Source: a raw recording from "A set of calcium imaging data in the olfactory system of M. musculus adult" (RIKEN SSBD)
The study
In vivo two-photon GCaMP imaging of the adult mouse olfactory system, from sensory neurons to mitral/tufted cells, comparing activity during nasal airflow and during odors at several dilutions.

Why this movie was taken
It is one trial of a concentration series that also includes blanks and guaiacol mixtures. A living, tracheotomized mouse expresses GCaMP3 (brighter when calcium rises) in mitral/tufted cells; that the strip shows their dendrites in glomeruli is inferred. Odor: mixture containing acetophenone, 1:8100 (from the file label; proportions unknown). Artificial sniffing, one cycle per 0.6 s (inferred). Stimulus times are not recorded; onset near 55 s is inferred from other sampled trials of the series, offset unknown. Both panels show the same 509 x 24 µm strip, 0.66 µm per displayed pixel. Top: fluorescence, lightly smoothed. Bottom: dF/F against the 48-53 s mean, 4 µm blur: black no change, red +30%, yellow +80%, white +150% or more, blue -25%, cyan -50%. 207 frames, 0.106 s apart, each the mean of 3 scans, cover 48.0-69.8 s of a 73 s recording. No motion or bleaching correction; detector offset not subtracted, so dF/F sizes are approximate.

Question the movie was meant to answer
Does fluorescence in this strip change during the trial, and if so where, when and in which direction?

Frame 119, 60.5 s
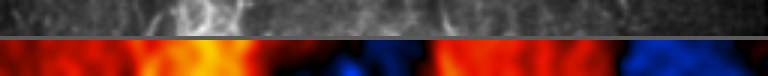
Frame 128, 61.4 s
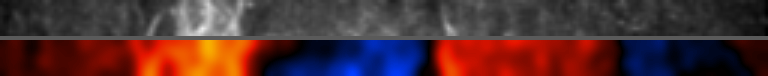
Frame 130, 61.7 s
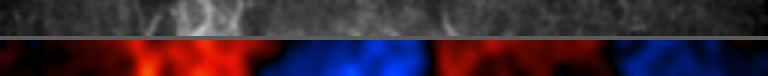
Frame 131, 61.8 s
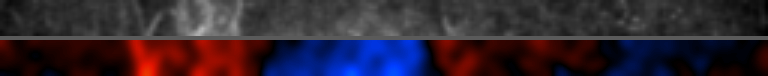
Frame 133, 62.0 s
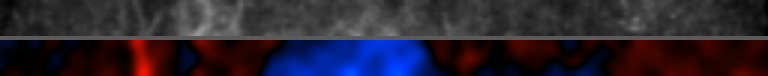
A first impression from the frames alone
One slender process charges slowly during odor and stays raised for at least 8 s after its neighbours collapse. Seen: the process becomes distinct from about 58.5 s. It is the only clearly raised structure by 62.3-62.4 s and is still about 13% up at 69.8 s. An oblique strand a few micrometres away does the opposite: it is strongly raised by 56.0 s with the first territory and has faded by 62.4 s. Two adjacent processes therefore have very different kinetics under the same odor, so a glomerulus-wide cause or a bulk shift of the tissue is a poor explanation. My earlier notes record the same process in other odor trials but not in the blank, with a shorter tail after guaiacol mixtures. Inference: one labelled cell with persistent firing, slow (for example metabotropic glutamate or plateau-type) calcium entry, or poor calcium clearance; it may be a passing dendrite of a glomerulus outside the strip. The odor-dependent tail is the least expected part.

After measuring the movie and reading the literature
One thin branch stays lit after smell ends
In one mouse, a thin branch in the brain's smell centre brightened in all four odor trials examined and not in the one blank: it came on about 3 seconds late and lasted more than 8 seconds past the odor with an acetophenone mixture (2 of 2 trials), but rose mainly as the odor ended and faded within about 4-5 seconds with a guaiacol mixture (2 of 2 trials).

What cannot be tested comes first: there is no z-stack, cell marker, drug or spike record, and one trial per condition in one mouse. Cell identity and mechanism are therefore inferred.

What is seen is robust. In a dim gap between glomeruli about 90 µm along the strip lies a thin straight process, invisible at rest. Measured as a ridge above its local background, it brightens after odor in 4 of 4 odor trials and 0 of 1 blank, and in each odor trial the change exceeds all 173 other positions tested. With acetophenone mixture (2 of 2) nothing detectable beyond 2-3 units happens for over two seconds; it is recruited at about 58 s and stays above half its peak to the end of the movie, more than 8 s after neighbouring glomeruli collapse at about 61.5 s. With guaiacol mixture (2 of 2) there is a weak signal late in odor (7-10 units), then a rise to half at 61.7 s, as the glomeruli fall, and a return to half by about 65 s. An oblique strand a few micrometres away instead follows the odor.

The display could not easily have made this. Frames are 3-scan averages, smoothed and gamma-compressed, so sizes are approximate and faint activity during bright glow is blurred; but a ridge injected under the glow was recovered, one injected in the blank was recovered, and moving or blurring baseline images gives at most +4 units against 45-66 observed. Points against a clean reading: a 1 px lateral step after acetophenone only, a brighter blank displaced by about 2 µm, and no way to exclude local depth change.

The first reader was right about the process but not about its being alone or about one slow kinetic. A spot 35 µm away also rises in 4 of 4 odor trials, matching closely after guaiacol (r 0.97, 0.96) but not by correlation after acetophenone (0.20, 0.27), and drifting up in the blank; other spots stay raised in 3 of 4. A fixed clearance defect is unlikely, since the same process falls from 90 to 25% in 2.7-2.8 s after guaiacol.

The favoured explanation is a mitral-type branch with a delayed or OFF-type persistent response. I could not show suppression during odor, and the acetophenone tail is not strongly sniff-locked, so circuit release and intrinsic persistent firing stay open, and a glial or interneuron process remains possible.

The kind of event is known. Nearest opened is PMC13066794: odor-specific OFF activity lasting seconds in mouse glomerular dendrites. Mitral cells also show slow and OFF responses (PMC4219419). A 2009 paper on persistent mitral discharge, closer by title, was not readable, and the source paper was not found. What remains new is a single branch with odor-dependent timing: a modest new example.

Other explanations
Alternatives as causes of the signal:
1. Astrocytic or interneuron process, about 17%: late, slow and not sniff-locked fits a non-neuronal or tonic signal; thin straight shape and rise at guaiacol offset fit a neurite better. Labelling specificity is inferred only.
2. Local axial movement or haemodynamic displacement, about 6%: lateral shifts cannot make it (max +4.0) and the oblique strand's centroid moves ≤0.35 px, but the 1 px step after acetophenone and lack of a z-stack leave local depth change open.
3. Poor calcium clearance as a fixed property of the process, about 4%: the same process falls from 90 to 25% in 2.7-2.8 s after guaiacol, yet stays above half for >7 s after its acetophenone peak; slow load-dependent clearance is not fully excluded.
4. Lingering odor, about 2%: glomeruli are at or below baseline.
5. Glow from neighbours, about 1%: outlasts them and survives local subtraction.
Within the neuronal explanation, circuit release/network OFF drive versus intrinsic plateau or self-sustained firing (metabotropic or NMDA-type) cannot be separated: offset timing favours the first for guaiacol, in-odor ramp and missing sniff-locking favour the second for acetophenone.
Blank caveat: field displaced 3 px and 1.4-2.2x brighter than in odor trials; the oblique strand has similar baseline contrast there (41 versus 31-49), which argues for nearly the same plane.

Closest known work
Nearest opened: PMC13066794. Same: mouse mitral/tufted dendrites in the glomerular layer, largely separate ON and OFF ensembles, odor-specific activity for seconds after a 5 s odor. Differs: whole glomeruli and trial averages; left as new is a single branch whose timing differs between two mixtures beside a branch with ON kinetics.
PMC4219419 (opened): mitral cells show slow rise and decay, persistent increase and occasional OFF responses; none detected in almost 1000 tufted cell-odor pairs, rarely in interneurons. Somata, not a branch.
PMC3578271 (opened): 3% of responding juxtaglomerular cells have OFF responses that follow offset when duration is changed. Different cell class.
PMC8059884 (opened): glutamate on mitral/tufted dendrites can build slowly or outlast odor. Possible input.
PMC4254087 (opened): rat mitral cells fire in long intrinsic bursts.
PMC3610170 (opened): offset responses can follow sniff bursts; here sniffing is inferred to be artificial.
Not readable: Patterson 2013 odor afterimage (PMC3761593) and Matsumoto 2009 'Odor-induced persistent discharge of mitral cells in the mouse olfactory bulb' (citation; search 25 did not return it). By title the latter may be the nearest precedent.

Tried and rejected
Rejected as main cause: lateral shift, blur, glow, saturation (<0.1%), duplicate frames, masked onset, chance position. Sniff-locking of the tail: rank 0.11-0.95 across trials; these used a poorly estimated peak frequency grid for labels, so I repeated it in Acp 1:8100 with injected positives: a 6-unit modulation is found, the real signal is not distinguishable from none; 3 units (rank 0.91) is borderline. Automatic guaiacol onsets of 55.4 and 59.2 s are small threshold crossings; half-rise is used instead. Dropped: inhibitory reading from G2 recovery near 65 s (no match with acetophenone); my earlier '1-2 s' guaiacol fall (measured 2.7-2.8 s); and 'unique' or 'same cell' claims for the x≈197 spot.

